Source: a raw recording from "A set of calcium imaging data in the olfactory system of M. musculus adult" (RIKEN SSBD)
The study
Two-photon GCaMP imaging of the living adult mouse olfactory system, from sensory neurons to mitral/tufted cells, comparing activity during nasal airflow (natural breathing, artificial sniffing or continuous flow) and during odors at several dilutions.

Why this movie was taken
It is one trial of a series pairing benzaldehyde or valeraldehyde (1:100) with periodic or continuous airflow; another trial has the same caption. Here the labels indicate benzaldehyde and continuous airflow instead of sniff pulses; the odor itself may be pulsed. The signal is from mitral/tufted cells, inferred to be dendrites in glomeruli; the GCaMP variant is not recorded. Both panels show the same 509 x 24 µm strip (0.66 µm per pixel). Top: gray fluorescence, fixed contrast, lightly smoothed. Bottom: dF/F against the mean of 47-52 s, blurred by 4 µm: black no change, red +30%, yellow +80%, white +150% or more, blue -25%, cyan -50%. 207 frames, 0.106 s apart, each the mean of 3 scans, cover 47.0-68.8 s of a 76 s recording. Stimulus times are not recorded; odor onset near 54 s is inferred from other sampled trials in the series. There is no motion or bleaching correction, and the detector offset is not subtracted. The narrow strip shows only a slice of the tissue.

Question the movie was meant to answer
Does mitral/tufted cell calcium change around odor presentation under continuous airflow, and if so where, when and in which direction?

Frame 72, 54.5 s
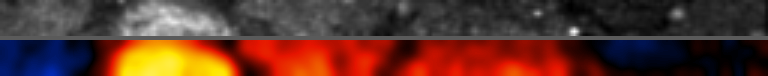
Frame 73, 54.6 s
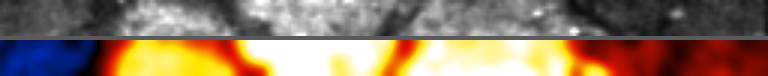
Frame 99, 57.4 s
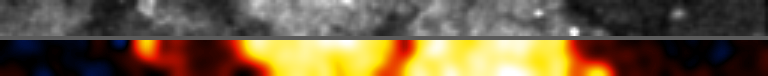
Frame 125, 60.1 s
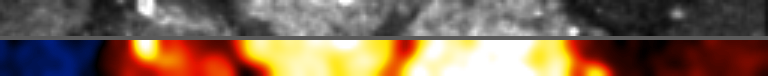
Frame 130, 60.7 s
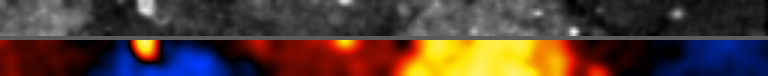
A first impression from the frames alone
The glomerulus that leads the odor response weakens, then switches to lasting suppression. Frames: the tufts jump to about +80-100% at 54.5 s, ahead of both mid-strip glomeruli. Their peaks shrink to about +40-50% and their gaps slip below baseline. After the last pulse they sink to about -30 to -35%, reach only about -15% by 66.8 s, and stay there to the end. The suppressed area matches the area excited at onset. In raw fluorescence this glomerulus starts clearly brighter than its surroundings and then fades into them, so part of its resting brightness was probably tonic calcium. Known: adaptation and presynaptic or periglomerular inhibition can depress glomerular input. Inference: continuous airflow sustains tonic input here, and the odor leaves it blocked, adapted or inhibited for at least 8 s. One glomerulus giving first excitation and then long suppression to a single odor train is not explained by the background.

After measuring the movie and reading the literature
Odor excites one glomerulus, then dims it
In one imaged strip of a mouse olfactory bulb, a glomerulus with a visible resting signal is excited by a train of benzaldehyde pulses under steady airflow, then stays below its resting level for at least eight seconds in 2 of 2 trials, but not after another odor in 2 of 2 trials under the same airflow.

What cannot be tested comes first: there is no recording of sensory input, no airflow-off period, no blocker and no calcium-insensitive channel, so the cause is open. The claim that this glomerulus (G2) responds first also fails a stricter test. Its lead is under one frame by absolute threshold and disappears in one of three benzaldehyde trials.

The lasting part is real. Under continuous airflow, benzaldehyde pulses raise G2 to +83%. Across ten pulses its peaks fall to about +35% and its troughs to -8%. Afterwards it sits at -28 to -29% for about five seconds, then climbs to -12% by the end. All 170 unblurred pixels in the ROI fall and all 44 frames from 61.3 to 65.9 s are below -20%, so averaging or blurring did not make it. Suppressed pixels lie within the area excited at onset. One reference spot and the neighbouring glomeruli hold steady; another spot, beside a glowing glomerulus, brightened.

It repeats in 2 of 2 benzaldehyde trials under continuous flow and in 0 of 2 valeraldehyde trials, although valeraldehyde's first pulse excites G2 to 101-137%. Mean drive over the train is similar in one of those trials (27% against 29-32%). This odor difference holds for continuous flow only: under periodic flow valeraldehyde leaves a 13% dip. Nor is G2 unique. Of seven strongly excited glomerulus-odor pairs, two fall by more than 10%, two by 5-7% and three do not.

G2 follows the sniff in both periodic trials, so it is airflow-sensitive. That continuous flow sustains its resting signal is inference. 'Blocked' is too strong: late pulses still raise it by about 40 points. In the one periodic benzaldehyde trial it is suppressed during the train, rebounds while its active neighbour stays near +95%, then falls again. That neighbour's persistent activity is therefore not sufficient.

I favour lost excitatory drive (about 50%) over inhibition within the bulb (about 35%), because published glutamate imaging links tuft suppression to reduced input (PMC8059884). Against me, benzaldehyde also drives the two neighbours far harder than valeraldehyde does, which lateral inhibition would need.

Biphasic glomeruli are known: 26 of 748 pairs in that paper. What may be new is the length of the undershoot after the odor under continuous flow, with same-field repeats. Iwata et al. 2017, the probable source, could not be opened, and its Figures 8/S8 may show these trials.

Limits: one field; two, one, two and one trials per condition; inferred stimulus times; an excerpt ending before recovery.

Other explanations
1. Lateral inhibition from persistently active G4 as sole cause (about 10%). For: G2 and G4 return together in 120/121 (r = -0.86, -0.80). Against: in 1 of 1 periodic trial G4 stays at 91-100% while G2 goes from -31 to +13%. G2 then falls again with G4 still high, so a partial contribution is open.

2. Inhibition within the bulb: periglomerular, GABA-B/D2 presynaptic, granule, centrifugal (about 35%). Not tested and not excluded. Benzaldehyde drives G3/G4 very strongly (train means 96-118%) and valeraldehyde does not (10-21%), so odor specificity could come from neighbours active during the train as well as from G2's own input.

3. Motion, focus, haemodynamics (under 3%). Against: confined to one glomerulus, s677 and neighbours stable, absent with valeraldehyde in the same field under the same airflow. Registration used the right end only.

4. Bleaching (under 1%). Against: partial recovery, flat neighbours.

5. Averaging, projection, blur or excerpting (under 2% for the undershoot). Three-scan averaging and 4 um blur cannot create a seconds-long drop present in every unblurred gray pixel. They do limit onset order, and display clipping at +150% biases it. The excerpt ends at 68.8 s of 76 s, so full recovery is unseen. The narrow strip hides active tissue outside it.

6. dF/F reference artefact (under 2%). Against: flat baseline, fall present in raw gray.

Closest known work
Nearest opened: PMC8059884 (passages read). Glutamate and calcium imaging of mitral/tufted tufts. Biphasic glutamate responses in 26/748 glomerulus-odor pairs (3.5%), pure suppression in 54/748 (7.2%); the same glomerulus differs between odors; suppressive tuft calcium often accompanies glutamate below baseline. Same: odor-specific excitation plus suppression of ongoing signal. Different: suppression scored only to 0.5 s after odor. Left as new: at least 8 s of post-odor undershoot under continuous airflow, with same-field repeats and a second odor.

PMC13116878 (passages read). Glomerulus-specific basal activity, partly airflow-driven, partly cholinergic. Same: resting activity that can be lost. Different: no post-odor undershoot in the passages read.

PMC3610170 (passages read). Habituating sniff-locked responses; no undershoot in the passages read.

PMC6397952 (passages read). Concentration-step responses on the scale of a sniff; not a seconds-long undershoot in the passages read.

Not opened, search listing only: PMC4585128 (title: habituation reflects reduced peripheral input), PMC7198493 (depolarization-induced silencing of receptor neurons), PMC7335155 (antagonism at sensory neurons).

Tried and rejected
- G2 responds first: not resolved; fails by absolute threshold in 1 of 3 benzaldehyde trials.
- G4's after-discharge as sufficient cause: contradicted in 1 of 1 periodic trial.
- Bright rest predicts undershoot: contradicted by trial 125.
- Strong first peak predicts undershoot: contradicted by trial 124 (137%, then -0.2%).
- Odor specificity under every airflow: not kept, because trial 126 dips 12.8%.
- Uniqueness to one glomerulus: R after valeraldehyde rises 112% then falls 12-14% in 2 of 2 continuous trials.
- Complete silencing from equal gray floors: dropped, contrast differs between movies.
- First registration call failed on a library argument and was replaced.

